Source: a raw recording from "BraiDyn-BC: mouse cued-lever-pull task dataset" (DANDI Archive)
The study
25 water-restricted, head-fixed mice were imaged across the dorsal cortex over 15 sessions while learning to pull a lever with the right forelimb within 1 s of a tone and hold it for water. The collection was made to relate cortex-wide activity to movement and learning.

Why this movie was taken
Training day 1, awake male VG1-GC#116 (VGluT1-Cre::Ai162, 102 days old). GCaMP6s in excitatory neurons reports population calcium, not single cells, through intact skull. Olfactory bulbs top, visual cortex bottom, left hemisphere left. Left panel: blue-excited fluorescence, fixed contrast. Right: blue minus violet dF/F against each pixel's 25th percentile in the clip, black -3.4%, white +21.1%, brighter = more active; some blood-flow signal remains on vessels. Excerpt 0-59.4 s, 199 frames, 0.3 s apart, each averaging 9 raw frames, so faster events blur. Spatial scale not recorded. Tones (0.2 s), each followed by a successful pull: 3.8, 28.6 s; water: 4.1, 29.2 s. Lever bouts: 0.2-0.6, 4.0-8.7, 11.5-13.6, 16.1-17.9, 19.4-20.3, 23.2-24.6, 29.1-33.3, 36.0-37.1, 40.2-41.2, 43.9-44.5, 46.5-47.2, 49.6-50.1, 52.9-55.1, 57.3-58.2 s. Licking accompanies many bouts.

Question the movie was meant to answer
Does cortical activity change around tones, pulls, licks and water, and if so where and when?

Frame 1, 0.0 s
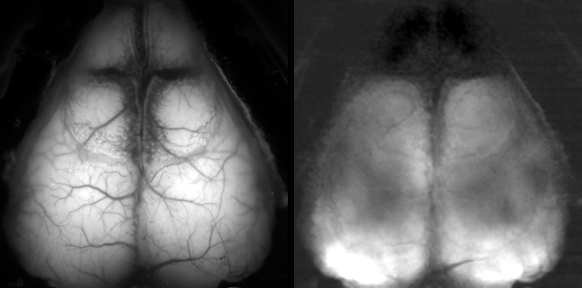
The dorsal cortex of an awake mouse is being filmed through the skull, with the olfactory bulbs in front, frontal and motor cortex behind them, somatosensory cortex at the middle and sides, and visual and retrosplenial cortex at the back. Excitatory neurons carry GCaMP6s, which brightens when spiking lets calcium in, so each pixel sums many cell bodies, dendrites and axons. The indicator decays over roughly a second and smears brief firing. These areas are linked by thalamic, callosal and long-range cortical connections, so signals for sound, reaching, licking and reward can spread widely. The left motor cortex mainly controls the right, lever-pulling forelimb. On day 1 the tone has probably gained little learned meaning, so pulls outside tones help separate movement from cue and reward.

The cortex is already active before any tone. Visual cortex is strongly raised on both sides, about 20% above the clip's reference and most at its left posterolateral edge, while frontal and central somatosensory-parietal cortex are both moderately raised, by roughly 6-8%. A medial strip near the midline is brighter on the left than the right. A lever bout starts at 0.2 s, within this frame's averaging window, but a GCaMP6s signal this strong in visual cortex probably reflects earlier activity, perhaps arousal or visual input.

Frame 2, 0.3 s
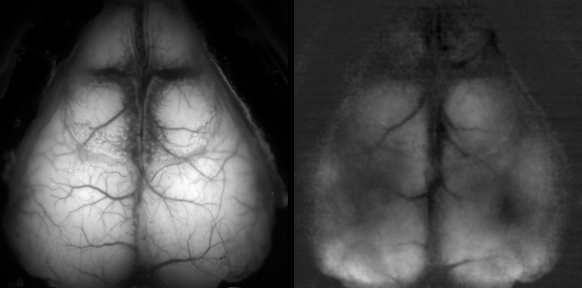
Excitatory activity across the dorsal cortex is subsiding from the state that preceded the clip. Visual cortex falls most, though its posterior edge stays the most active territory on both sides. Frontal cortex remains modestly raised, and the left medial strip has faded until it only faintly exceeds the right. A drop in shared arousal or visual drive could lower many areas together through thalamocortical and neuromodulatory input.

Right visual cortex loses about half its signal in 0.3 s. In other GCaMP6s transgenic mice the mean half-decay was about 0.4-0.65 s (PMC4177405), so the earlier firing was probably one brief, synchronous burst that had already ended. The fall is in the calcium-sensitive fluorescence itself, while the blood-sensitive reference barely changes in visual cortex, so blood volume and brain movement probably add little to it.

The lever bout is under way, yet left forelimb cortex shows no selective rise over the right. A small response could be hidden by the broad decline or still be building in the slow indicator.

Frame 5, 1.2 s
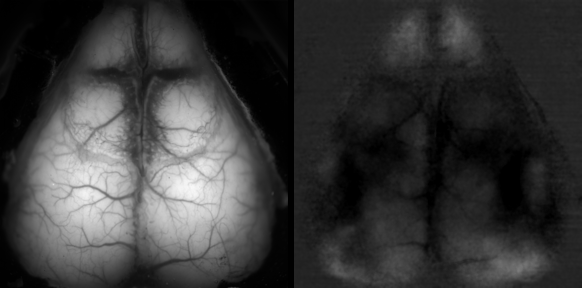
Excitatory activity in most of the dorsal cortex keeps falling for about a second, on both sides, and much of it now sits near or below the 25th-percentile reference. The decline is smooth over successive moments, which fits calcium clearing from GCaMP6s after an earlier active period better than one brief brain movement would. Lateral parietal territories, probably barrel cortex, fall early and lowest on both sides, while a small patch just anterolateral to each, probably orofacial somatosensory cortex, stays raised at first and fades later, fitting the single lick contact at 0.4 s. Increased blood volume could deepen these lows. Posterior visual cortex stays relatively high, now more on the right.

The olfactory bulbs do the opposite, brightening together from about 0.9 s. Mitral and tufted cells may be responding to sniffing; the blood-sensitive reference changes little there.

The lever bout ended at 0.6 s, and left forelimb motor cortex shows no delayed rise. Any response to this pull is too small to stand out from the bilateral decline.

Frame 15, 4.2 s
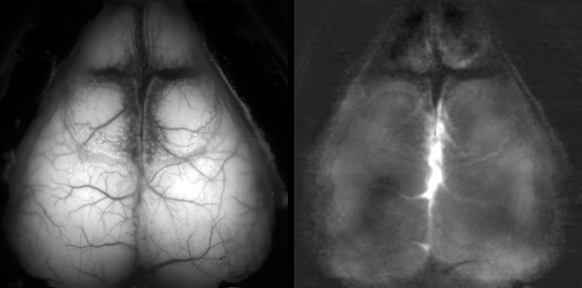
Around the first tone and pull, excitatory activity rises together across both hemispheres. Between 3.6 and 4.2 s, spanning tone, pull, first lick and water, frontal, parietal and visual cortex all brighten and the central parietal lows partly fill. Such a shared jump probably combines arousal, movement and sensory feedback; these events fall too close together to separate, and left forelimb motor cortex does not stand out from the right.

The intense midline streak is not cortical firing: it follows the superior sagittal sinus and its draining veins, and it brightens in both the calcium-sensitive and blood-sensitive signals, as expected if blood leaves the sinus. Large midline draining veins lose blood at locomotion onset in other awake mice (PMC11931294), so this flare probably marks movement onset and may inflate part of the nearby cortical rise.

Before the tone, the parietal lows had deepened by 1.8 s while right visual cortex briefly brightened again. By 2.7 s paired lateral patches had become active and persisted, so they are not tone responses. They occupy the territory that fell lowest after the first bout, probably whisker (barrel) cortex, so whisking is a plausible cause. The bulbs plunged from near baseline to far below it between 2.1 and 2.7 s with little change in the blood-sensitive reference, so reduced bulb firing, perhaps with slower sniffing, is likelier than blood flow.

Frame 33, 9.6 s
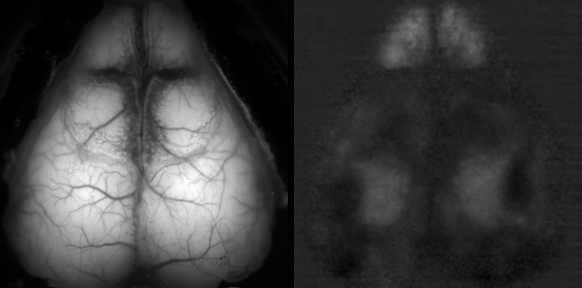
After the rewarded pull, the shared activation breaks up into area-specific activity that outlasts the tone and water. By 5.1 s, anterolateral frontal cortex, paired lateral patches and right visual cortex are strongly active. These lateral patches lie clearly in front of the ones seen before the tone and are probably orofacial somatosensory cortex; tongue and jaw control with oral feedback could drive them and the frontal territory, since licking begins at 4.0 s. The pre-tone patches, probably barrel cortex, sink instead.

The orofacial and frontal areas then weaken, while paired central parietal fields, probably limb and trunk somatosensory cortex, sharpen and stay high from about 6.0 to 9.0 s. Medial frontal cortex stays low. The fields fade substantially by 9.6 s, just after the lever bout ends at 8.7 s, consistent with postural and limb feedback during holding, although licking lasts exactly as long. The right forelimb territory is the stronger in mid-hold (7.2-7.8 s), but the left becomes the stronger around release (9.0-9.6 s), a possible trace of the right forelimb letting go.

The sinus signal is gone by 5.1 s, supporting a brief vascular effect. The bulbs go from deeply dark to bright as cortex quiets, perhaps with a change in sniffing.

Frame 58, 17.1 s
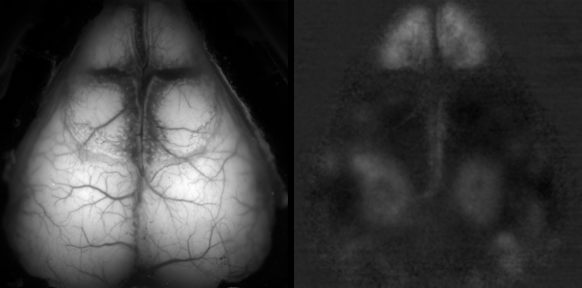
Excitatory activity alternates between two bilateral patterns that follow movement even with no tone or water. Between bouts, at 10.8 and 15.9 s, lateral patches in probable barrel cortex are active while parietal activity sinks, which could reflect whisking; visual cortex joins, the right from 13.8 s and both sides strongly by 14.7 s. During the bouts, at 12.0-13.2 s and again at 17.1 s, the paired parietal fields return. At 12.0 s frontal and orofacial cortex rise too, but at 17.1 s they stay low. The first bout came with a second of licking and the other with only a touch at 16.1 s, so this widespread activation follows licking better than pulling.

This recurrence strengthens the limb and posture explanation for the parietal fields over a reward one. At 13.2 and 17.1 s the left field also extends brightly anterolaterally, probably forelimb somatosensory cortex, about 5% above its right counterpart: a clear hint of right-forelimb feedback.

Venous signal reappears around both bouts, starting near lick contact at 11.2 and 16.1 s, fitting a vascular response to movement onset. The bulbs brighten late in both bouts and once between them, so they do not simply oppose cortex.

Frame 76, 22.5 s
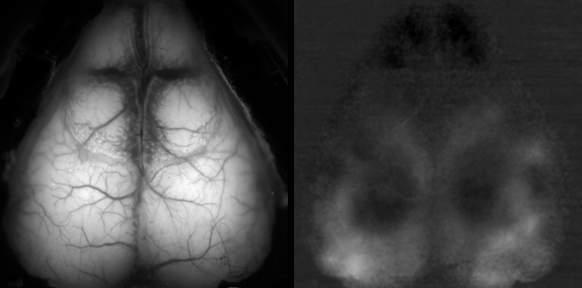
The same bilateral cycle repeats around another unrewarded pull, without tone or water. As the bout ending at 17.9 s closes, the parietal fields fade. By 18.9 s paired lateral patches, probably barrel cortex, are strongly active with weaker medial posterior strips, probably retrosplenial or medial visual cortex. This precedes the 19.4 s bout, so neither a tone nor that pull triggers it; whisking or rising arousal could.

During the bout the parietal fields return as the lateral patches wane, and venous signal flares again with the lick contact at 19.4 s. The fields peak at 20.1-20.4 s, as the lever is released, fitting limb and posture feedback plus GCaMP6s lag. The forelimb territory starts brighter on the right but ends brighter on the left, by about 3% at 20.7-21.0 s, again the side expected for right-forelimb feedback.

Cortex is mostly quiet by 21.6 s, apart from left barrel and visual patches. Within a second visual cortex rises strongly, the left first and then both sides, with weaker medial frontal activity, while the parietal fields stay low, all before the 23.2 s bout. The bulbs are dark during the pull and bright afterward, so their brightening is not tied to bouts themselves.

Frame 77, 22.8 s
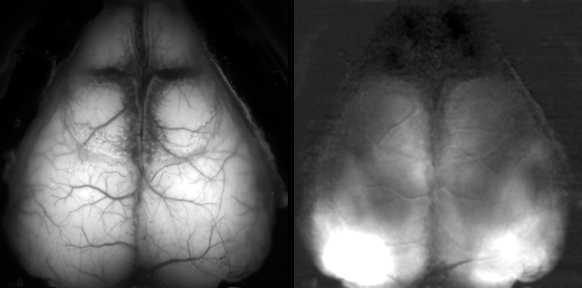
Excitatory neurons in visual cortex fire in a strong bilateral surge just before the next unrewarded pull. Within one 0.3 s step, visual cortex goes from raised to beyond the display range on the left and to about 20% on the right. Medial frontal and motor cortex rise too, and the parietal lows fill. GCaMP6s rises much faster than it decays, so synchronous firing could produce this jump. The calcium-sensitive fluorescence itself jumps while the blood-sensitive reference stays nearly flat, and most vessels and the midline sinus stay darker than the tissue, unlike the venous flares around earlier pulls, so the source is very probably neuronal.

The bout begins only at 23.2 s, so pull feedback cannot be the cause; an arousal shift, eye movement or visual input could be. So could an abnormal discharge: brief, large, widespread events occur in some other GCaMP6 mouse lines (PMC5604087), although nothing here identifies one. A medial strip is brighter on the left, perhaps motor preparation for the right forelimb. A similar visual and left-medial pattern appeared at 0.0 s, just before another bout. The bulbs remain dark, apart from the cortical surge.

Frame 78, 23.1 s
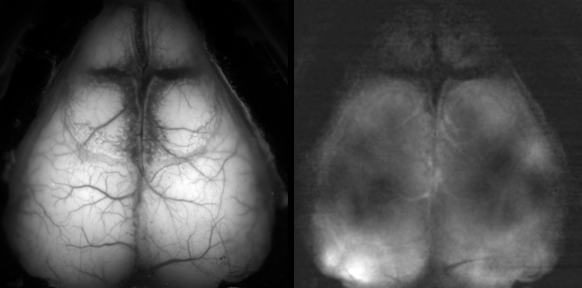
The visual surge collapses as the lever bout starts: the bout's 23.2 s onset falls within this frame's averaging window. In one 0.3 s step right visual cortex drops by more than half, while the left stays strongly active, most at its posterolateral edge. The left medial strip fades nearly to match the right, and the parietal lows deepen again.

The drop is fast even for GCaMP6s, whose half-decay averaged about 0.4-0.65 s in other transgenic mice (PMC4177405), so firing probably stopped abruptly. The blood-sensitive reference has hardly moved, so blood volume does not explain the fall, though veins near the midline turn from darker to brighter than tissue, as around other movement onsets. The bulbs rise from dark to slightly above baseline. The same steep loss followed 0.0 s at another bout onset.

A right lateral patch, probably orofacial somatosensory cortex, now stands out without a clear left match as licking starts at 23.2 s. Left forelimb cortex shows no selective rise, though pull feedback has barely had time to register.

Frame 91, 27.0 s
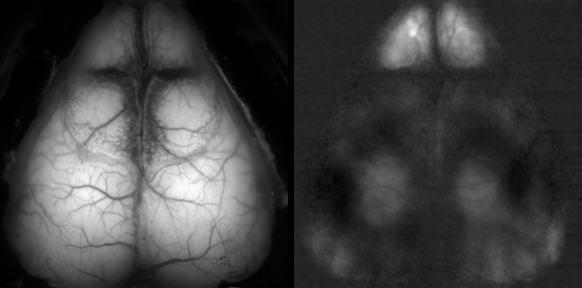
Around this unrewarded pull, excitatory activity passes from anterolateral frontal cortex to the central parietal fields, much as it did after the first reward, so water is not needed for the sequence. By 24.3 s anterolateral frontal and orofacial cortex are strongly active, more on the right, while medial frontal-motor cortex and probable barrel cortex are low. Licking from 23.2 to 24.2 s could drive this pattern. The right orofacial patch noted at 23.1 s gained a weaker left match by 23.7 s.

After release at 24.6 s, activity broadens across frontal cortex and the parietal fields by about 25 s, and frontal cortex then fades. The parietal fields instead rise to a second peak at 26.1-26.4 s, with the left forelimb territory about 4% above the right. That is too late for indicator lag from the pull, but a separate lick contact comes at 25.8 s with no recorded bout, so a new limb or postural movement is probably involved. By 27.0 s the fields remain only modestly active in quiet cortex.

The sinus flares again at 25.8 s, so pulling is not required for that vascular effect. The bulbs turn from very dark to bright, reaching about 15%, and stay bright as cortex quiets; the blood-sensitive reference changes by only about 2%, so bulb firing is likelier than blood flow.

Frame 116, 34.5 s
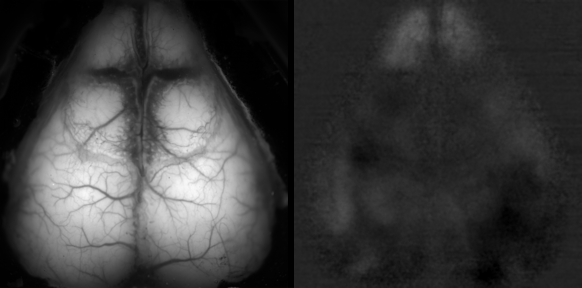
The second rewarded trial produces much the same bilateral sequence as the first, but it starts before the tone or pull. Cortex is quiet at 27.9 s. As licking begins at 28.3 s the parietal fields and the left forelimb territory start to rise. By 28.8 s, after the 28.6 s tone but before the 29.1 s pull, both fields are clearly active and the left forelimb territory is about twice its right counterpart. An unrecorded limb movement or reach toward the lever is probably involved. By 29.4 s, just after pull onset and water, anterolateral frontal and orofacial cortex are strongly active too. Medial frontal-motor cortex stays low, and the forelimb lead then switches to the right until about 30.6 s.

Frontal activity wanes by about 31 s although licking continues to 32.3 s, while the parietal fields stay high through the long hold, outlasting the licks, still clear at 33.3 s as the bout ends and nearly gone by 34.5 s. This supports the holding-feedback explanation. The left forelimb territory is again the brighter at release. Visual cortex is only weakly raised and then sinks, so its strong right-sided activity after the first reward was not a fixed reward response.

The sinus flare begins by 28.2 s with the licking, so neither tone nor pull starts it. The bulbs go dark just after the pull, then brighten and fade with cortex.

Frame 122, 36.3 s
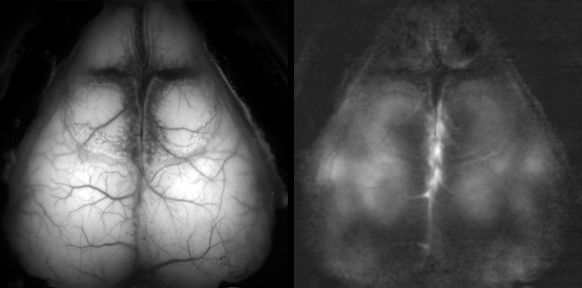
Excitatory activity again switches from the between-bout pattern to the pull pattern, without tone or water. From 34.8 s lateral patches in probable barrel cortex become active, the left first and the right catching up by 35.4 s. Medial frontal-motor cortex rises weakly while the parietal fields stay low. No task tone plays, so whisking or an arousal shift could drive these patches.

As licking starts at 35.9 s and the bout at 36.0 s, this pattern gives way within about 0.6 s to the central parietal fields, orofacial patches in front of the barrel ones and weaker frontal arcs. The left parietal field and its anterolateral extension rise first and are brighter than the right, the forelimb territory by about 4%, supporting right-forelimb feedback; medial frontal-motor cortex stays low.

The sinus flare starts at 35.7 s, in the averaging window that contains the first lick, so it marks movement onset rather than the pull itself. The bulbs fall as cortex rises, as they did at 29.4 s in the second rewarded pull.

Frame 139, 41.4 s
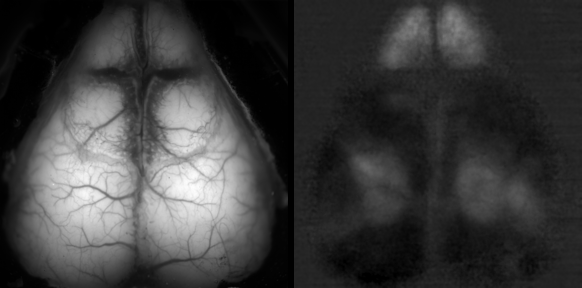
Two more unrewarded bouts bracket another bilateral cycle, and the parietal fields now look like separate subregions. Just after the 37.1 s release, the right field's posteromedial part, probably hindlimb or trunk cortex, becomes the strongest, while the anterolateral forelimb part stays stronger on the left. Frontal arcs and visual cortex are also raised. By 38.1 s mainly the fields remain, fitting GCaMP6s decay or continued postural movement.

By 39.6 s lateral patches in probable barrel cortex are strong on both sides, medial frontal-motor cortex is weakly raised and the fields have sunk, all before the 40.2 s bout. This recurring state could reflect arousal or whisking.

During that bout the fields return, brightest in the left anterolateral part, which exceeds its right counterpart by 5-6%, the largest difference so far. This focus persists at 41.4 s, just after release, as visual and frontal cortex fall low. Its recurrence strengthens the case for right-forelimb feedback, though the right field and a patch lateral to it are also active. Licking is brief here and anterolateral frontal activity correspondingly weak. The sinus flare is weaker this time and starts with the lick contact at 39.9 s. The bulbs again brighten as cortex quiets.

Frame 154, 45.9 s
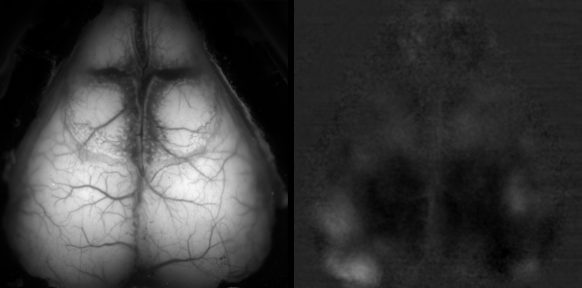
Another short, unrewarded pull gives a further clear sign of right-forelimb feedback. The left anterolateral focus of the previous bout has faded by 42.0 s, as expected if GCaMP6s decays once limb movement ends. The between-bout state then returns: by 42.9 s lateral patches in probable barrel cortex are active on both sides, a right medial frontal patch is weakly raised and the parietal fields have sunk.

As a lick contact at 43.7 s and the 43.9 s bout begin, tissue brightens broadly with a strong sinus flare, so part of that rise is probably vascular or movement-related. By 44.4 s both parietal fields are back, with the left anterolateral focus, probably forelimb somatosensory cortex, strongest. It remains at 45.0 s, after release and after the flare, while its right counterpart is dark, so a shared vascular artefact is an unlikely cause. Neighbouring forelimb motor cortex shows no matching left bias.

By 45.9 s the fields sink and left posterolateral visual cortex and the barrel patches are active, before the 46.5 s bout. The bulbs brighten with the pull, then return to near baseline.

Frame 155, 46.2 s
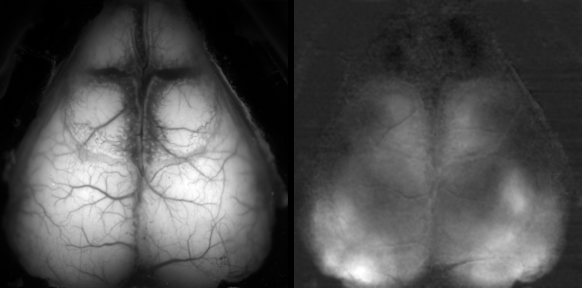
Excitatory neurons across the posterior cortex fire in another abrupt bilateral surge, just before the unrewarded 46.5 s bout. The patches already active at 45.9 s, left posterolateral visual cortex and the right barrel patch, intensify, and activity spreads through visual and lateral cortex on both sides. Medial frontal-motor cortex rises moderately in both hemispheres, and the parietal lows fill.

Pull feedback cannot explain a rise before bout onset. A shift in arousal, visual input or eye movement could, and preparatory body movement or an abnormal synchronous discharge is also possible. The pattern closely resembles 22.8 s, which likewise preceded a bout, but most pulls so far lacked it, so it is not a required step in pulling.

Most surface veins stay darker than tissue and the bulbs darken slightly, which argues against uniform brightening. Vessel edges sharpen with a tiny brain shift, but visual cortex brightens by more than 10% in the calcium-sensitive signal with about 1% change in the blood-sensitive one, far more than such a shift could produce. Frontal activity is nearly symmetric, though the left medial strip extends farther back, offering only weak support for right-forelimb preparation.

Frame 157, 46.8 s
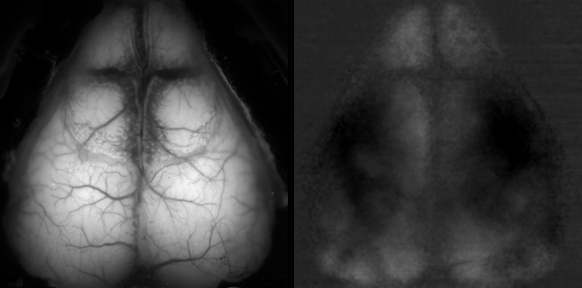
The posterior surge collapses as the pull begins, within about 0.6 s and on both sides. By 46.5 s, as the bout starts, the visual and right barrel peaks have already shrunk. By 46.8 s, mid-bout, only modest visual activity remains, and anterolateral frontal and lateral parietal territories have sunk to the bottom of the range, most on the right. The signal roughly halves in 0.3-0.4 s, at the fast end for GCaMP6s, so the burst of firing probably ended as abruptly as at 22.8 s. A 1-2% fall in the blood-sensitive reference points to some added blood volume, too little to explain the collapse. No sinus flare accompanies it.

The left medial frontal-motor strip decays least and now clearly outlasts the right. That asymmetry could reflect control of the right forelimb, though the same strip led before the bout, so it need not be pull-specific. A faint left anterolateral parietal island lacks a clear right match, but the parietal fields have not returned. The bulbs brighten as cortex falls, with a nearly steady blood-sensitive reference, which fits a change in sniffing better than blood flow.

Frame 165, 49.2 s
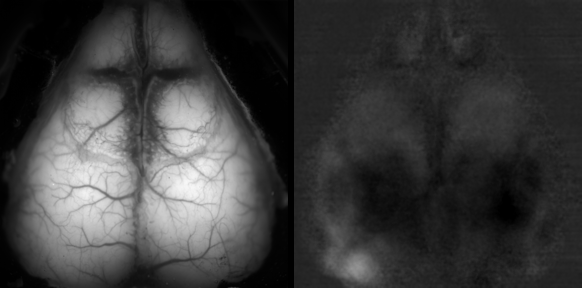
The pull's limb response arrives late, again favouring the left hemisphere. At 47.1 s, as the 46.5-47.2 s bout ends, both parietal fields emerge from low surroundings, and they stay clear at 47.7 s. The left has an anterolateral arm, probably forelimb somatosensory cortex, and a rounder posteromedial part, perhaps hindlimb or trunk; a vessel sharpens the division between them. The right shows mainly the rounder part. This supports right-forelimb feedback on top of bilateral postural input. A small left frontal focus without a right match could be forelimb motor cortex, though it is weak. The medial strip from the last note is gone by 47.7 s, so the two are probably separate.

The fields fade through 48.3 s at a pace fitting GCaMP6s decay. Right barrel cortex is very low then, perhaps deepened by blood flow, and the bulbs brighten before dimming. By 49.2 s, ahead of the 49.6 s bout, left posterolateral visual cortex becomes strongly active with weak bilateral frontal activity: the between-bout state returns, here mostly one-sided.

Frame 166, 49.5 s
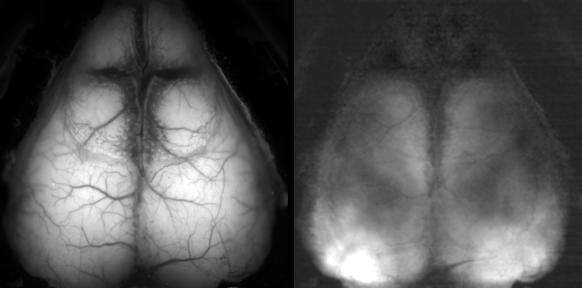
Excitatory neurons in posterior cortex fire in another abrupt bilateral surge, this time at the start of an unrewarded pull. Left posterolateral visual cortex, already active at 49.2 s, goes beyond the display range, and right visual cortex joins from near baseline within one step. Medial frontal-motor cortex rises on both sides and the parietal lows fill. The 49.6 s bout begins within this frame's averaging window, so preparation and pull onset cannot be separated. The earlier left-sided activity does precede the pull, though, and limb feedback would not be expected to peak in visual cortex. Arousal, eye movement, visual input or an abnormal synchronous discharge fits better.

The surge at bout onset resembles 0.0, 22.8 and 46.2 s, each with a brighter left medial strip. That recurrence modestly supports right-forelimb preparation. Veins sharpen again, the sinus stays darker than tissue and the bulbs stay dim, and the brain shifts very slightly. The blood-sensitive reference again changes only about 1% while right visual cortex gains about 17%, so neither blood volume nor that shift can make the jump.

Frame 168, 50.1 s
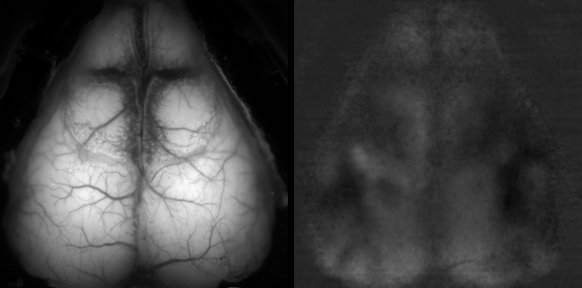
The posterior surge collapses as the mouse pulls, exposing a left-sided response that fits right-forelimb feedback. By 49.8 s, just after the 49.6 s onset, visual cortex has dropped steeply on both sides, while orofacial patches and a small left anterolateral parietal focus, probably forelimb somatosensory cortex, emerge. By 50.1 s, as the bout ends, the focus stands out with an arm running posteromedially and no comparable right match. It looks clearer mainly because surrounding signal falls, so the neurons there need not be firing more than at 49.8 s. No lick contact accompanies this pull, and anterolateral frontal cortex fades, so the focus does not need licking.

The left medial frontal-motor strip again outlasts the right, as at 46.8 s, consistent with right-forelimb control, though it also led before the pull. Probable barrel cortex is very low, especially on the right.

The collapse is at or beyond the fast end for GCaMP6s, so firing probably stopped abruptly. The sinus and veins darken at 49.8 s, then lose contrast as the bulbs brighten, but the blood-sensitive reference over visual cortex changes by only about 1%; a small vascular contribution would not readily explain the localised left focus.

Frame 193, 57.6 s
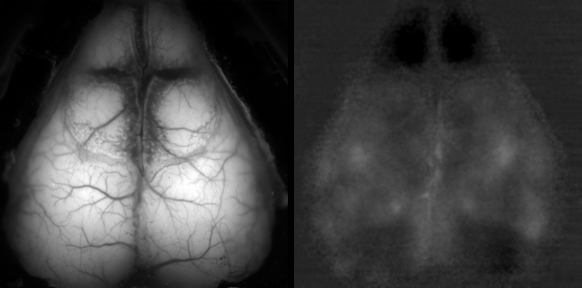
A longer, unrewarded pull brings back the full bilateral sequence, and the left-sided forelimb bias returns before release. After the left parietal focus fades into quiet cortex by 51.3 s, the between-bout state returns. At 52.5 s, ahead of the 52.9 s bout, medial frontal-motor, barrel and visual cortex are raised on both sides while the parietal fields are deeply low, most on the left. The blood-sensitive reference rises there, so added blood is not the cause, though subtracting that rise deepens the low.

By 54.0 s, mid-hold, with licking from 52.9 to 54.4 s and a sinus flare, the fields, orofacial patches and anterolateral frontal cortex are strongly active. The forelimb territory leads on the right until about 53.7 s, then on the left, reaching roughly 12% against 7% at 54.6 s. At 55.2 s, just after release, the flare is gone but the fields and left lead remain, supporting a neuronal source; the fields nearly disappear by 56.4 s, consistent with GCaMP6s decay. Two-limb or postural feedback early in the hold, followed by right-forelimb feedback, would fit.

During the 57.3 s bout, weak anterolateral foci appear on both sides, right slightly stronger at first and left by 57.6 s. The bulbs again swing between dark and bright.

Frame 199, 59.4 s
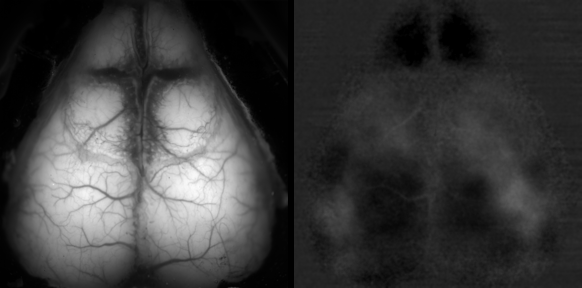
The short unrewarded pull ends with a left-then-right sequence in the parietal fields, followed by the between-bout state. At 57.9-58.2 s, late in the bout, the left anterolateral focus, probably forelimb somatosensory cortex, becomes about 3% brighter than its right counterpart. The sinus flare has gone by then, which favours a neuronal source and supports right-forelimb feedback.

Just after the 58.2 s release, the right field becomes stronger and outlasts the left through 58.8 s, as after the 37.1 s release; limb repositioning or postural adjustment could drive it. Probable orofacial cortex sinks, the left first and deeper.

By 59.4 s the fields are low, deeper on the left, while probable barrel patches, stronger on the right, and frontal cortex rise without a task tone. The bulbs go from dark to bright and back to dark with little sign of blood-volume change, so a change in sniffing is possible. Across the clip, cortical changes track movement bouts and licking more consistently than tone or water; two rewarded trials cannot separate these events.

